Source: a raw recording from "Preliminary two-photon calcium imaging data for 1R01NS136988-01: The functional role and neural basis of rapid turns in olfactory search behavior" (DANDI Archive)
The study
In the fly central complex, GLNO neurons relay self-motion information through the paired noduli to the EPG compass neurons, which track heading. The authors image left and right GLNO neurons in tethered flying Drosophila during mechanical or visual stimulation simulating rotation at different speeds, to ask how mechanosensation helps estimate self-rotation in rapid flight turns (saccades).

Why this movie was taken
It is one of many recordings, not chosen for its content; this session used visual yaw motion. The fly is a 3-day-old female (sub-27), R76E11-Gal4 driving UAS-GCaMP7f and UAS-tdTomato. Left panel: GCaMP7f, brighter with calcium. Right panel: tdTomato, an activity-independent reference, same field. The file's channel labels appear swapped, so channels were assigned from their dynamics. The two noduli lie one above the other; which is the fly's left is not stated, and the picture may be rotated or mirrored. Excerpt of 59.69 s, 157 frames about 0.38 s apart, each averaging 6 raw frames; background subtracted, smoothed, fixed contrast set separately per panel; motion and bleaching not corrected. Stimulus times, wing movements and scale are not given.

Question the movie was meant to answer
Does GLNO calcium in each nodulus change during flight with visual yaw motion, and how do the two sides compare?

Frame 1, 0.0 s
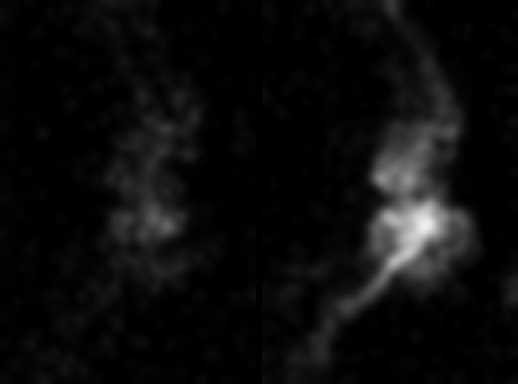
GLNO neurons gather self-motion signals in the gall and lateral accessory lobe, beside the central complex, and send axons to the noduli, a pair of small neuropils flanking the midline. Other work shows that they contact PEN neurons there. PEN neurons carry angular velocity and shift the EPG activity bump as the fly turns, so an imbalance between left and right GLNO populations could tell the compass which way, and how fast, the fly is rotating. This session asks whether visual yaw motion during flight changes GLNO calcium, and whether the two sides move in opposite directions or together.

The tdTomato reference shows both arbors: the terminals fill two adjacent noduli, and a neurite bundle reaches each from its own outer side, one from above and one from below. GCaMP7f is faint in both noduli, so GLNO calcium is probably low, with somewhat more signal in the lower one. That lead does not yet mean stronger activity there, because tdTomato is also brighter in the lower nodulus, which suggests denser arbor, higher expression or better focus. With one time point and no stimulus timing, this serves only as a provisional starting level for each side.

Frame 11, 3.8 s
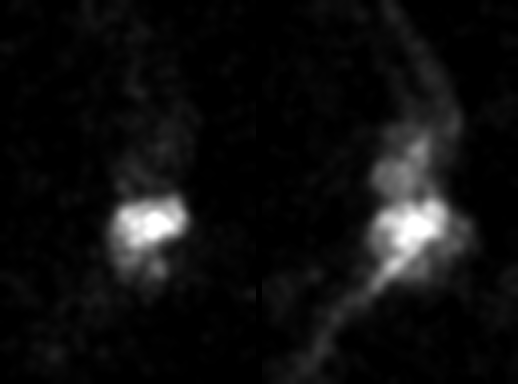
The GLNO populations swap which side leads: calcium first rises modestly in the upper nodulus, then surges in the lower one while the upper falls. From about 1 to 3 s GCaMP7f is brighter in the upper arbor despite its weaker tdTomato, so the balance between sides follows activity as well as labelling. Between 3.1 and 3.8 s the lower nodulus brightens from near background to saturating the display, and the upper becomes fainter than before.

Strong depolarisation of the lower arbor's neurons probably opened calcium channels in their terminals, while the other side lost excitation or was inhibited. This opposite change is what a signed rotation signal to PEN neurons would look like, but without stimulus or wing records it could reflect visual motion or the fly's own turn. TdTomato also shifts slightly toward the lower nodulus, perhaps through focus change or GCaMP bleed-through, but far too little to explain the surge.

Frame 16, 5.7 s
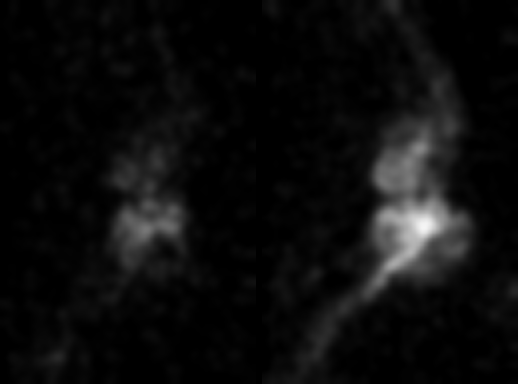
The lower nodulus's GLNO neurons end their burst, and the two sides begin to drift back toward balance. Calcium there stays near its peak from 3.8 to 5.0 s, ebbs slightly by 5.4 s, then halves by 5.7 s. The burst therefore holds for more than a second and a half before ending steeply, which suggests sustained firing rather than one brief volley, though display saturation hides its true peak. Spiking probably slackened around 5 s, after which pumps and exchangers cleared calcium; GCaMP7f's own decay means the neurons may have quietened sooner than the signal.

The upper nodulus stays faint throughout the burst and brightens slightly only at 5.7 s, as the lower one fades. That would fit release from inhibition or a change in rotation drive, but one frame is thin evidence.

TdTomato remains strong in the lower arbor, so the loss is not the arbor leaving focus. Its slight dimming alongside GCaMP, while the incoming neurite stays equally bright, favours bleed-through for the earlier tdTomato shift.

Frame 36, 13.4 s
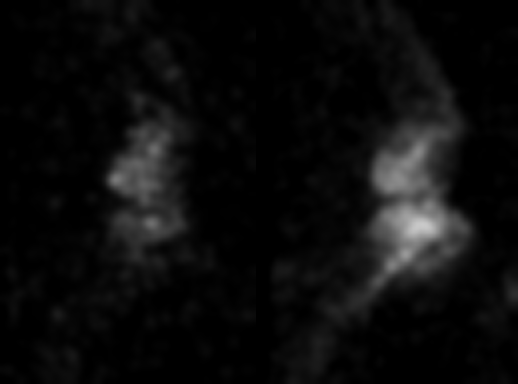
The GLNO neurons trade the lead again, and then once more briefly. The lower nodulus fires a second burst at 6.9 to 7.3 s while the upper goes dim, after a trough near 6.1 to 6.5 s when both were about level. By 8.4 s the lower side's calcium has collapsed and the upper nodulus leads; it still does at 9.6 and 10.7 s despite its weaker tdTomato, so this handover reflects activity.

The upper side then fades through 11.9 and 12.2 s before the lower has risen at all, and both are dim together for a moment. At 12.6 and 13.0 s the lower side flares to about half burst strength with the upper still low, and by 13.4 s the upper leads again. The dim moment is thus the crossing point of a small, short reversal rather than a shared drop in both sides.

Repeated reversals strengthen the case for a signed rotation signal, from opposing drive or cross-inhibition, and it need not be all-or-none. It could follow alternating visual yaw or the fly's own turning attempts. TdTomato dims across the lower arbor at 13.4 s by more than bleed-through explains, so a small focus shift may exaggerate the end of that flare, though it would not readily brighten the upper side.

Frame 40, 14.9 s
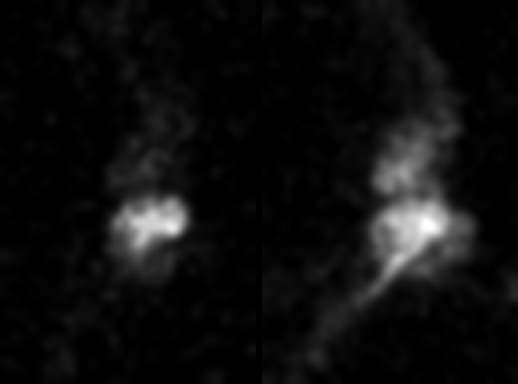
The lower nodulus's GLNO neurons fire a third burst. Their calcium stays low through 14.5 s, then jumps to near display saturation within one frame, while the upper nodulus falls to near background. Such a fast rise suggests strong spiking and calcium entry, probably triggered by a new bout of visual rotation or a turn attempt.

The upper side had already been fading between 13.8 and 14.5 s, leaving the two nearly even before the surge. Inhibition triggered by the burst therefore cannot explain the whole decline; waning drive probably came first, with possible cross-inhibition or opposing input adding the last drop. TdTomato in the upper arbor changes only as much as the loss of GCaMP bleed-through predicts, so the silence is real.

Calcium rises most in the core of the lower arbor and more weakly along the margin near the incoming neurite. The outer flank, which tdTomato also labels, hardly brightens, and the neurite bundle stays dim. Calcium entry is therefore concentrated in the terminals, and that flank may hold non-releasing branches or belong to another cell type.

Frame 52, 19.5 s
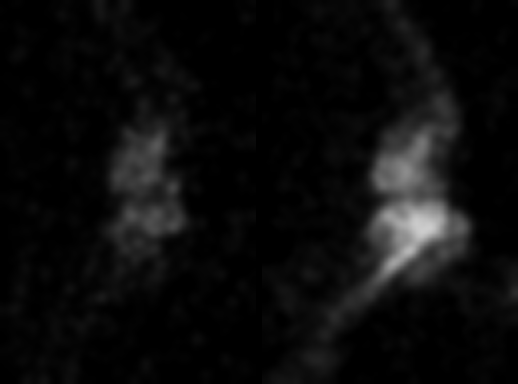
The lower nodulus's GLNO neurons sustain their third burst, then quieten as the upper side recovers. Lower-arbor calcium dips at 15.7 s, peaks around 16.5 to 17.2 s, and declines from 18.0 s to a low level by 19.5 s. At over 3 s, this outlasts the first burst; the dip and second rise suggest renewed spiking rather than slow GCaMP7f decay, probably from continuing rotation drive or repeated turn attempts.

The upper arbor stays near background through 18.7 s although tdTomato shows it is still in view, so its silence is real. It brightens only at 19.5 s, reaching near parity as the lower side fades. This repeats the 5.7 s pattern, favouring reciprocal control, though opposing inputs could produce it without cross-inhibition.

The margin of the lower arbor next to the neurite follows the core up and down at about half its brightness, so it behaves like sparser terminals of the same neurons. The tdTomato-labelled outer flank stays almost silent even at the peak.

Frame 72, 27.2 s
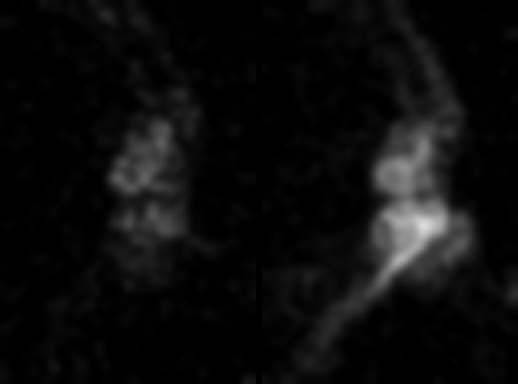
The GLNO neurons settle into a quieter state, with the upper nodulus leading most of the time and the lower one producing no large burst. Upper-arbor calcium rises after 19.5 s and stays raised from about 20 to 22 s. It dips at 22.6 to 23.0 s, with the lower slightly ahead, recovers, and dips more deeply at 25.3 s as the lower side briefly takes the lead with a small rise. By 25.6 s the two are level, and through 27.2 s the upper is back in front. TdTomato shows both arbors throughout, so these swings reflect activity.

The two sides thus remain opposed even when neither fires strongly. That suggests a graded signal hovering near its balance point, perhaps while rotation drive or turning is weak and changes sign.

The upper side's level looks modest beside the lower side's bursts, but relative to its own silent state it has risen about fivefold, similar to the lower side's rise from quiet to burst. The upper plateau may therefore be that side's active state, reported by a fainter arbor, rather than a resting baseline. Directional bias in the rotation remains another possible reason for the difference. Both sides being partly active also argues against all-or-none mutual inhibition.

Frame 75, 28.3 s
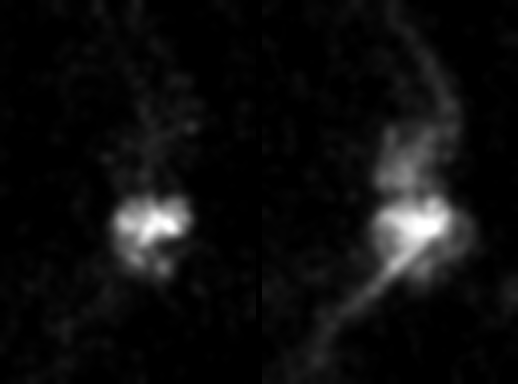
The lower nodulus's GLNO neurons fire another large burst, their fourth, ending the quiet period. Their calcium stays low through 27.9 s, then jumps to display saturation within one frame. Anatomical work finds only about two GLNO neurons per side (PMC6283239), so such a jump probably means one or two cells raising their spike rate sharply rather than many being recruited.

The upper side begins to quieten first: its calcium fades at 27.5 and 27.9 s and nears background at 28.3 s. The same order preceded the third burst. Because GCaMP7f decays slowly, upper firing probably fell even earlier, so inhibition triggered by the full burst cannot explain the whole decline. A shared upstream rotation signal that withdraws excitation from one side before strongly exciting the other would fit better, with cross-inhibition perhaps deepening the silence. TdTomato in the upper arbor falls only as far as lost GCaMP bleed-through predicts, so the drop is real.

Within the lower arbor, calcium is again highest in the core, with weaker spots along the margin, while the labelled neurite bundle stays dim.

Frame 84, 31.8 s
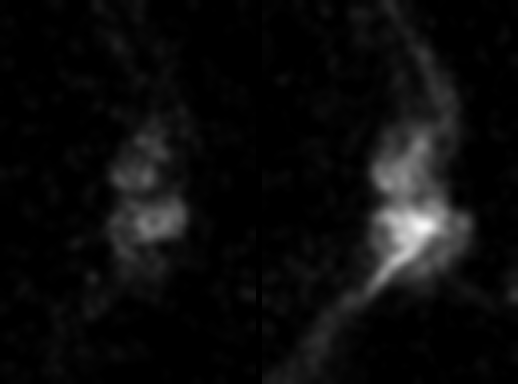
The lower nodulus's GLNO neurons hold their fourth burst for about 2 s, then quieten, and the upper side switches back on. Lower-arbor calcium stays at display saturation from 28.3 to 30.2 s, which suggests continued spiking, probably under sustained rotation drive or a prolonged turn attempt. It falls through 30.6 s and reaches a low shoulder by 31.0 s that persists to 31.8 s, still above its quiet level. A shoulder this long outlasts simple clearance after the steep fall, so weak firing probably continued. Core and margin fade together in proportion.

The upper arbor stays near background until 31.4 s, even though the lower has already lost most of its burst calcium, then brightens within one frame at 31.8 s. This late return, also seen after the first and third bursts, fits release from suppression that lasts until lower-side firing is very low, or restored excitation. Because both sides are partly active at 31.8 s, the lower need not fall silent first. TdTomato rises in the upper arbor only as much as returning GCaMP bleed-through predicts, so the recovery is real.

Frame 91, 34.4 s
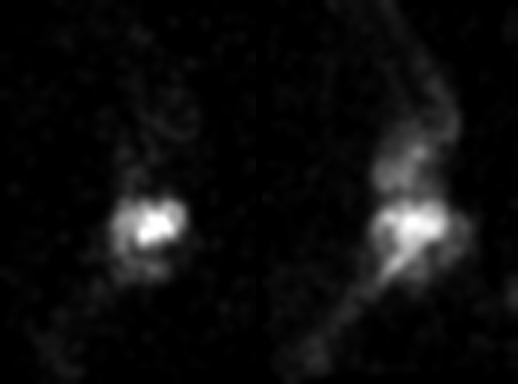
The GLNO neurons complete another handover: the upper side takes the lead, then the lower side fires its fifth large burst. Lower-arbor calcium leaves its shoulder after 31.8 s and reaches its quiet level by 32.9 s, while the upper arbor leads from 32.1 s. This strengthens the reciprocal pattern.

The upper signal weakens from 32.9 s while the lower is still at its lowest; at 33.7 s the lower has risen and moved slightly ahead. It then brightens strongly at 34.1 s and saturates the display in its core at 34.4 s, as the upper nears background. The upper side's early decline again precedes any visible lower-side rise, which favours a shared rotation signal shifting drive between sides over inhibition by the burst itself, though inhibition could finish the job. The rise takes about three frames, which suggests that spike rate built up rather than peaking at once. TdTomato keeps the upper arbor in view and dims no more than lost bleed-through predicts, so its silence is real.

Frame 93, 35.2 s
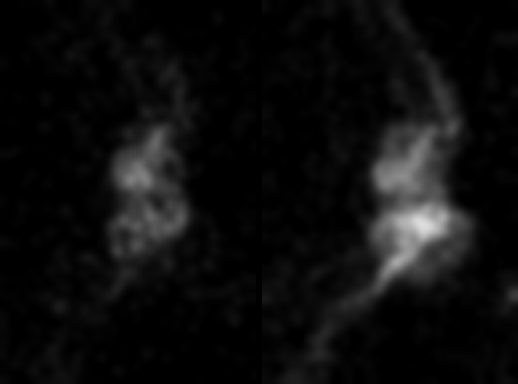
The lower nodulus's GLNO neurons abruptly end their fifth burst, and the upper side takes back the lead. Lower-arbor calcium drops below display saturation by 34.8 s and is dim at 35.2 s, so the bright phase lasts only about a second, a short burst like the second one. So fast a fall suggests firing stopped sharply, probably because rotation drive ended or reversed, leaving GCaMP7f to decay. Core and margin fade together, leaving a weak, patchy mesh.

The upper arbor begins recovering at 34.8 s, while lower-side calcium is still high, and brightens further at 35.2 s, including the neurite where it enters the nodulus. This earlier overlap need not mean both sides fire together, since lower spiking may already have stopped; release from inhibition and a switch in opposing inputs both fit. TdTomato follows the GCaMP changes on both sides as bleed-through would, so the handover is real.

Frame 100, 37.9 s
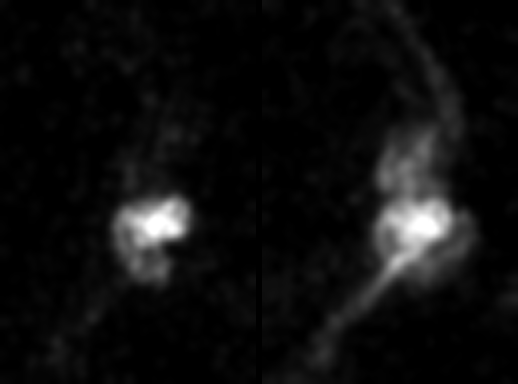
The GLNO neurons complete another handover, and the lower nodulus's side builds into a sixth large burst. The upper side holds its lead through 36.0 s while lower-arbor calcium is at its quiet level. The sides cross at about 36.3 s, and by 36.7 s the lower is ahead. Lower calcium climbs gradually at 37.1 and 37.5 s, then jumps to saturate the display in the core at 37.9 s, as the upper sinks to background.

This climb of about a second and a half is slower than the single-frame jumps of the third and fourth bursts, so the lower side can respond in a graded way. Rotation drive that grows over time, raising spike rate, could produce it. The upper side falls in step, which fits a shared signed input as well as cross-inhibition strengthening with lower-side firing.

The margin climbs alongside the core at about half its brightness, so it shows no sign of a separate threshold and probably contains sparser terminals of the same neurons. TdTomato still shows the upper arbor clearly, and its slight dimming is what lost bleed-through predicts.

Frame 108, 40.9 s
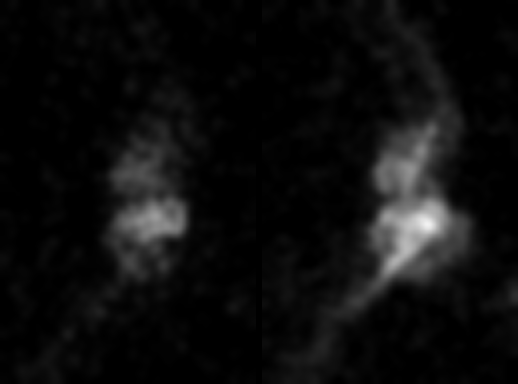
The lower nodulus's GLNO neurons fire their sixth burst in two pulses, and the upper side switches back on only after the second. Lower-arbor calcium stays at display saturation through 38.3 s, falls to a moderate level at 39.0 and 39.4 s, rebounds strongly at 39.8 s and eases by 40.9 s. The rebound requires renewed calcium entry, probably because rotation drive or a turn attempt briefly slackened and then resumed, as in the third burst.

The upper arbor recovers only faintly during the dip, returns to near background with the second pulse, then brightens clearly at 40.9 s while the lower still leads. Lower-side calcium is similar at 39.0 and 40.9 s, yet the upper response differs, so suppression does not simply track that calcium level. GCaMP7f lag could hide differences in firing, or a separate input may re-excite the upper side. TdTomato brightens in the upper arbor at 40.9 s by about what returning GCaMP bleed-through adds, so this recovery is real.

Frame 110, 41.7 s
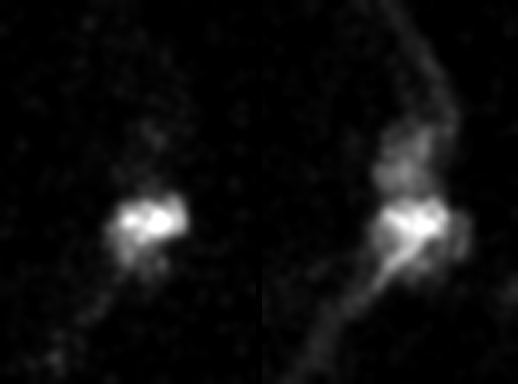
The lower nodulus's GLNO neurons re-ignite before their calcium has cleared, adding a third pulse to the sixth burst. Lower-arbor calcium rises strongly by 41.3 s and saturates the display in the core at 41.7 s, which requires renewed spiking, probably from returning rotation drive or another turn attempt.

The upper side's recovery was brief: its calcium is clearly lower by 41.3 s and near background at 41.7 s, falling as the lower rises. Unlike before the third and fourth bursts, no earlier upper decline is resolved here, so cross-inhibition and a shared signed input both fit. TdTomato still shows the upper arbor, so its calcium loss is real.

With pulses this closely spaced, GLNO output looks more like a drive that fluctuates within one direction than a simple alternation between sides. The core again responds most, the margin more weakly.

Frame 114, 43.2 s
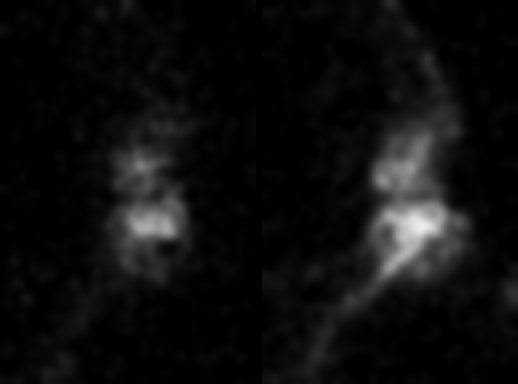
The lower nodulus's GLNO neurons sustain the third pulse of their sixth burst for more than a second, then quieten sharply as the upper side switches back on. Core calcium stays near or at display saturation from 41.7 to 42.9 s, suggesting continued spiking, probably under steady rotation drive or a prolonged turn attempt. It drops to a moderate level within one frame at 43.2 s. GCaMP7f decays slowly, so firing probably fell abruptly, by 42.9 s or soon after.

The upper arbor stays near background until 42.9 s and brightens clearly in that same frame, while the lower still leads. As at 40.9 s, this overlap may only be calcium lingering after lower firing has slackened; release from inhibition and a reversal of signed input both fit. TdTomato rises in the upper arbor and falls in the lower by about what GCaMP bleed-through predicts, so both changes are real.

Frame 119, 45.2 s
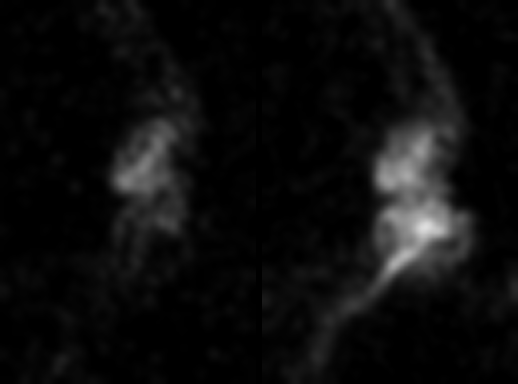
The lower nodulus's GLNO neurons finally end their sixth burst, and the upper side takes back the lead. Lower-arbor calcium drops to a dim, patchy mesh by 43.6 s, then eases to its quiet level and holds there to 45.2 s. With no new pulse, unlike after 40.9 s, spiking has probably stayed low while pumps and exchangers clear the remaining calcium. Core and margin fade together.

The upper arbor draws about level at 43.6 to 44.0 s, leads clearly by 44.4 s and then holds, with its incoming neurite faintly active at 45.2 s. It settles without a large overshoot. That fits a return to ongoing firing better than a strong post-inhibitory rebound, though an opposing drive is also possible. The quick handover supports reading the 43.2 s overlap as lingering lower-side calcium.

TdTomato keeps both arbors clearly in view, becoming slightly brighter in the upper and weaker in the lower, mostly as bleed-through from GCaMP would. The handover is therefore real.

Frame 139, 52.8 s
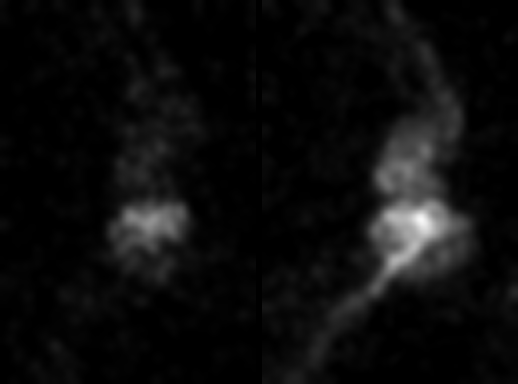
The GLNO neurons hold a second quiet period, waver, then hand over again. From 45.2 to 50.1 s the upper nodulus keeps its lead while lower-arbor calcium stays low, much as after 19.5 s. This steady difference suggests ongoing upper-side firing under weak or constant drive.

At 50.5 and 50.9 s the upper side dips and the lower rises slightly to take the lead, before the upper recovers at 51.3 s. Like the reversal at 25.3 s, this small swing shows that the sides stay opposed without a large burst, as expected if a signed signal briefly crosses its balance point. The two are near parity at 51.7 s. The upper falls at 52.4 s while the lower is still low, and at 52.8 s the lower leads clearly with the upper near background.

This repeats the order before the third, fourth and fifth bursts, which fits one signed rotation signal shifting drive, with or without cross-inhibition. Lower-arbor calcium remains below display saturation, so this is either a weaker response or a burst still building. TdTomato keeps the upper arbor in view, dimming no more than lost bleed-through predicts, so its silence is real.

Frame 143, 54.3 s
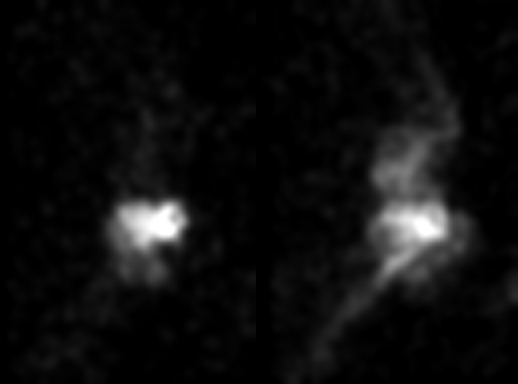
The lower nodulus's GLNO neurons build their seventh large burst, so the moderate lead at 52.8 s was an early stage rather than a separate weak response. Their calcium rises by 53.2 s, pauses at 53.6 s, climbs again at 54.0 s and saturates the display across much of the core at 54.3 s. This climb of about 1.5 s probably reflects rotation drive or a turn attempt that strengthened unevenly.

The upper side reappears faintly at 53.6 s, after nearing background at 53.2 s, and fades again by 54.3 s. That small reversal fits a momentary weakening of one signed input or brief relief from cross-inhibition. The lower side's pause is less certain, because tdTomato dims in the lower arbor at 53.6 to 54.0 s well beyond any bleed-through, so a small focus shift may have hidden part of its calcium. The upper arbor shows no gain in tdTomato large enough to explain its reappearance.

Within the lower core, calcium is highest at one spot at 54.0 s before a broader region saturates, suggesting that some terminals respond earlier or more strongly; the margin stays weaker.

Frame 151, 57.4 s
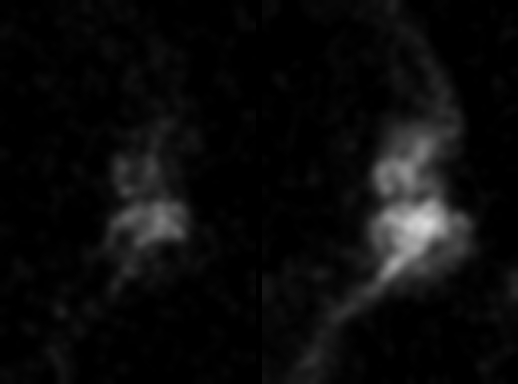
The lower nodulus's GLNO neurons hold their seventh burst for over two seconds, then quieten as the upper side begins to recover. Core calcium stays near or at display saturation through 56.2 s, with a slight sag at 55.9 s, is still high at 56.6 s and collapses by 57.0 s. Spiking was probably sustained by continuing rotation drive or a turn attempt, weakened a little, then fell sharply around 56.6 s, leaving GCaMP7f to decay.

The upper arbor stays near background until 56.6 s and reappears faintly at 57.0 s. TdTomato there changes little over this interval, so focus does not explain the recovery's start. The lower side still leads at 57.4 s, probably through lingering calcium; release from inhibition and returning drive both fit.

The lower margin stays moderately active during the burst, and the incoming neurite shows a faint GCaMP7f rise. TdTomato in that neurite does not change, so the rise is probably real calcium in the axon, far smaller than in the terminals.

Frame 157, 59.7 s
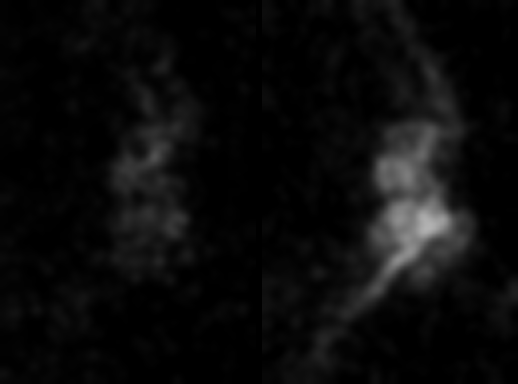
The GLNO neurons complete the handover: lower-side calcium keeps clearing after the seventh burst, while the upper side recovers, takes the lead, then fades. The lower arbor dims steadily from 57.4 to 58.9 s with no new pulse, as expected if spiking had already slackened. The upper arbor is still weak at 58.2 s, overtakes at 58.5 s, holds to 58.9 s and eases until both sides are dim and level at 59.7 s.

Unlike the steady recovery after the sixth burst, this rise and fall suggests a brief post-inhibitory rebound or a short opposing drive. Several earlier lower-side rises began with the same upper-side easing, but none is seen here. TdTomato in the upper arbor falls only slightly, mostly as lost bleed-through, so its fading is largely real; in the lower it dims at 59.7 s beyond that, perhaps through focus.

Overall, the sides mostly change in opposition. The lower nodulus gives the larger bursts in absolute terms, but its arbor is also more strongly labelled, and each side rises about fivefold from its own quiet level, so the difference in drive may be modest. Without stimulus or wing records, visual yaw cannot be separated from the fly's own turning.

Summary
GLNO neurons carry self-motion signals into the paired noduli, where the connectome shows that they contact the PEN neurons that shift the compass (PMC9477501). There are only about two per side (PMC6283239), so each signal reflects very few cells. In this fly the two sides mostly change in opposition. The lower nodulus alternates between low calcium and seven large bursts: about 3.8–5.4 s, 6.9–7.3 s, 14.9–18 s, 28.3–30.6 s, 34.1–34.8 s, 37.9–42.9 s (three pulses) and 53.2–56.6 s. Onsets range from one frame to about 1.5 s, so drive probably varies in strength. The upper nodulus sinks to near background during bursts and is otherwise raised, most steadily at 45.2–50.1 s. Smaller reversals at 12.6–13.0, 25.3 and 50.5–50.9 s show that opposition is graded. A signed rotation signal, reciprocal inhibition or both could produce it. Both sides are dim at 12.2 s, in mid-crossing, and at 59.7 s, and both are partly active during handovers such as 43.2 s.

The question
The movie answers partly. GLNO calcium clearly changes in each nodulus, and the sides move oppositely (correlation about −0.8). At 14.9, 28.3, 37.9 and 54.3 s the lower is bright and the upper near background; at 8.4, 22.2, 36.0 and 45.2 s the upper leads despite weaker tdTomato. The tdTomato panel carries some GCaMP7f signal, which explains most of its small shifts within both arbors; its signal in the lower neurite and outer flank does not follow the bursts, so focus does not explain the reversals. The lower bursts are larger in absolute terms, but the lower arbor also has about twice the tdTomato. Each side rises about fivefold from its quiet level, and peaks per unit of label are within roughly a third of each other. Without stimulus times, wing records or confirmed flight periods, the changes cannot be assigned to visual yaw, the fly's own turning or flight state, nor can sides be matched to left and right.

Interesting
1. The falling side usually goes first. The upper often loses much of its signal before the lower rises (12.2, 13.8–14.5, 27.5–27.9, 33.3, 52.4 s), and at burst ends the lower falls before the upper returns (18.4–19.5, 31.0–31.8 s). One signed signal driving two sides, each with its own threshold, would do this without either side commanding the other. Confidence is moderate: the order recurs, but some handovers overlap and sampling is slow. Test with faster imaging of both noduli, then silence one side's GLNO neurons and see whether the other's decline persists.

2. The lower side's larger bursts may not mean stronger activity. The same asymmetry appears in this fly's other visual yaw recording, which points to labelling or depth as well as to any bias in turning. Confidence is moderate. Test with balanced left and right yaw, wing tracking and label-normalised calcium in several flies, correcting for GCaMP7f bleed-through.

3. An outer flank of the lower arbor is clearly labelled by tdTomato but hardly responds during bursts, here and in this fly's other recording. The margin beside the neurite, in contrast, follows the core at about half its brightness with no delay. The flank may hold branches without calcium entry or another R76E11 cell. Confidence in the silence is good; its cause is uncertain. Test with single-cell labelling.

